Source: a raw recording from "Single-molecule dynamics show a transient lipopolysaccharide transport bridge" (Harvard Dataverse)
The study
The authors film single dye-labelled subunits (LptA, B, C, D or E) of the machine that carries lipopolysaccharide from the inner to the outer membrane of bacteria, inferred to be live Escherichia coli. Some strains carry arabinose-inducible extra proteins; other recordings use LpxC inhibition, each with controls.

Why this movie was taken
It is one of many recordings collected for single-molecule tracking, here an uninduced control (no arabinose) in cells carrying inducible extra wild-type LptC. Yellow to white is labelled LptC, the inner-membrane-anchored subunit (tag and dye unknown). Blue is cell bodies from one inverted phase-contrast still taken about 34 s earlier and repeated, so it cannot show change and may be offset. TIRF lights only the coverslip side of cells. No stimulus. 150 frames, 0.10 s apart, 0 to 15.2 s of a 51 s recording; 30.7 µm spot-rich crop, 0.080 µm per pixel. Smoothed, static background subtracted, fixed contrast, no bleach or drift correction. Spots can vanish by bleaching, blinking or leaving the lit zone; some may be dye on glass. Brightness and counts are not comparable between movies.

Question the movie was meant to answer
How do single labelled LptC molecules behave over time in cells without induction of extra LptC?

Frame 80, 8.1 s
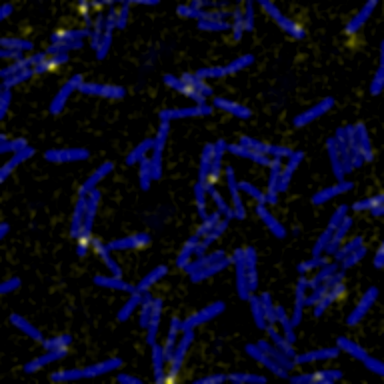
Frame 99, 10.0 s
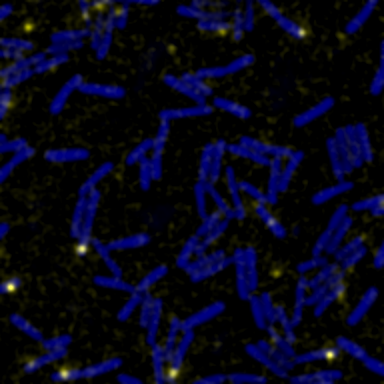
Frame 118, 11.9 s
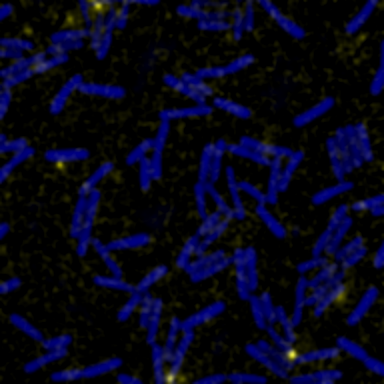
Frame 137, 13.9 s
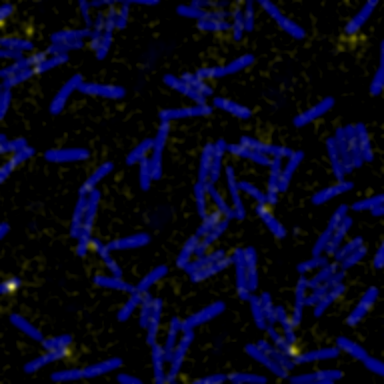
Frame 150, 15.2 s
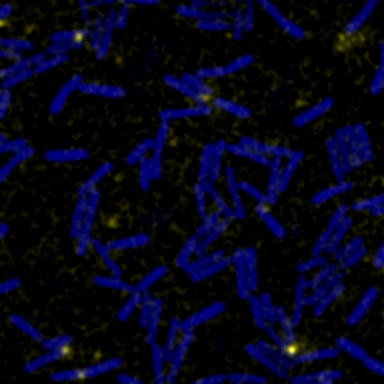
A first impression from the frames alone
LptC stays at one place in the cell, goes dark, relights there, then leaves along the cell. Seen: the signal keeps within about 0.15 µm from about 9.4 to 11.3 s and is essentially lost by 11.9 s. It is back at almost the same point near 12.8 to 13.0 s, then lies about 0.5 to 0.7 µm along the cell by 13.4 s; a signal still farther along is present at 14.7 s. Faint signals also lit close to this place near 1.9 and 3.2 to 3.5 s. Inference: this is one of the better candidates here for a held LptC that becomes mobile, because the sequence is in-cell and the late departure shows the dye is not simply stuck to glass. The recurrence could instead mean the membrane has a site that different LptC molecules visit. Blinking, a newly arrived molecule and the 3 s gap without tight tracking all prevent a claim of bridge release.

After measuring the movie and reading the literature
One LptC molecule stops, then moves off
In one bacterium, a labelled piece of the lipopolysaccharide-transport machine stood almost still for about 1.3 seconds and then moved off in plain view, probably after wandering in; a later flash near the same place was already moving and does not show a re-used site.

LptC is anchored in the inner membrane and joins the protein bridge that carries lipopolysaccharide outward. A free LptC should wander; one in a bridge should stand still. The first reader saw LptC stay near a cell end, go dark, relight in the same place and leave.

The order is different. In this one cell the spot stays put for 13 frames from 9.4 s, scattering by 15 and 30 nm, then leaves at 10.7 s and is 0.39 µm away by the next frame, still in view. It recrosses the place, drifts toward the pole and fades. Fitting error cannot explain this: static spots as dim as the moving one would appear to step 20-49 nm, not 178 nm. The departure alone beats shuffled steps (p=0.0005). A fainter spot moves in beforehand, brighter than anything in 48 dark frames of the same area, though with no fit one frame before it.

The relit spot is near the old place in 1 of 8 frames and then moves 1.0 µm away. A random point in that half of the cell would be passed so closely in 7.8% of cases. A blink or a newcomer would both do. Earlier lights were mostly elsewhere. Re-use of a site is not shown.

The main doubt is whether one molecule made every phase, because brightness triples as it stops. The mobile spot is dimmer toward the cell edge, where membrane curves out of the lit layer, and brightens when it recrosses the place, except in one dim frame. A separate mover added to held frames would have been noticed in 81% of trials. A hidden second dye remains possible.

Stop-and-go candidates occur in all five other movies, but exceed shuffled tracks in three, and complete catch-and-release does so in only two. In the main movie the automatic detector finds 3 switches among 51 in-cell tracks and scores none as complete, including this one. So the claim is about this molecule, not about how often LptC does it.

What is seen is a stop and a departure. What held it is untested: no other subunit is visible, and an incomplete complex, the cell wall or contact with glass could do it. The image processing could not create the sequence, but cropping and selection of this example say nothing about frequency.

The source paper could not be opened; its title already states a transient bridge. Nearest opened are TonB and FepA tracking in E. coli and temporary arrest in mammalian membranes. One worked LptC example is all that may be new.

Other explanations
(1) Two emitters: a static dye lights at 93 and bleaches near 106 while a dim LptC moves nearby. For: brightness jump at 93, drop at 107. Against: injection test, which misses 19% of cases, and brightness at 109-111. About 22%. 
(2) Anchoring other than a complete bridge (inner-membrane complex, peptidoglycan, cell-glass contact). Not excluded; about half of the cases where the hold is one molecule. 
(3) Chance slow stretch of plain diffusion: 0.24% for this track, more after searching 51 in-cell tracks in this movie; <5%. 
(4) Single permanently glass-stuck dye: excluded by movement away in consecutive frames. 
(5) Site visited by different LptC molecules: unsupported; about 5%. 
(6) Processing: smoothing, one static background, fixed contrast and no averaging over time cannot make a spot stop and go. The saturated peaks were masked in the fits and could slightly distort positions. Cropping to spot-rich areas and choosing this example bias how common it looks. The phase still is 34 s older, so cell-edge positions may be offset.

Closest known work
Nearest opened: PMC5147803 (passages): single-molecule tracking of TonB (inner membrane) and FepA (outer membrane) in E. coli, transient contacts inferred from mixed confinement. Same: trans-envelope partners tracked in live cells. Differs: other proteins, population fits. 
PMC5691105 (passages): temporary arrest of single membrane proteins for seconds in mammalian cells; same behaviour, other organism and cause. 
PMC10842706 (source; could not be opened): same machine and transient bridge by title. 
PMC12498426 (passages) and PMC12644819 (passages): cite it; no LptC tracking in the passages read. 
PMC11458178, PMC12738788, PMC13742822 (abstract-length): structure and conformational dynamics. 
Left as new: only this one worked example of an LptC stop and departure, which the source may already show.

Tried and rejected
Site re-use by counting later localizations within 0.1 µm (2 vs 0.7 expected here, up to 46 vs 4.1 elsewhere): rejected, since the same nearby molecule is counted repeatedly. 
Low detection threshold gave mostly noise. 
Induced/uninduced rates not compared: spot density and contrast differ. 
The automatic detector scores this case as a release only, because it did not link the dim arrival; it finds 0 full catch-and-release tracks in the main movie (p=1.0). 
Brightness before and after the gap cannot identify the emitter, as brightness depends on position.

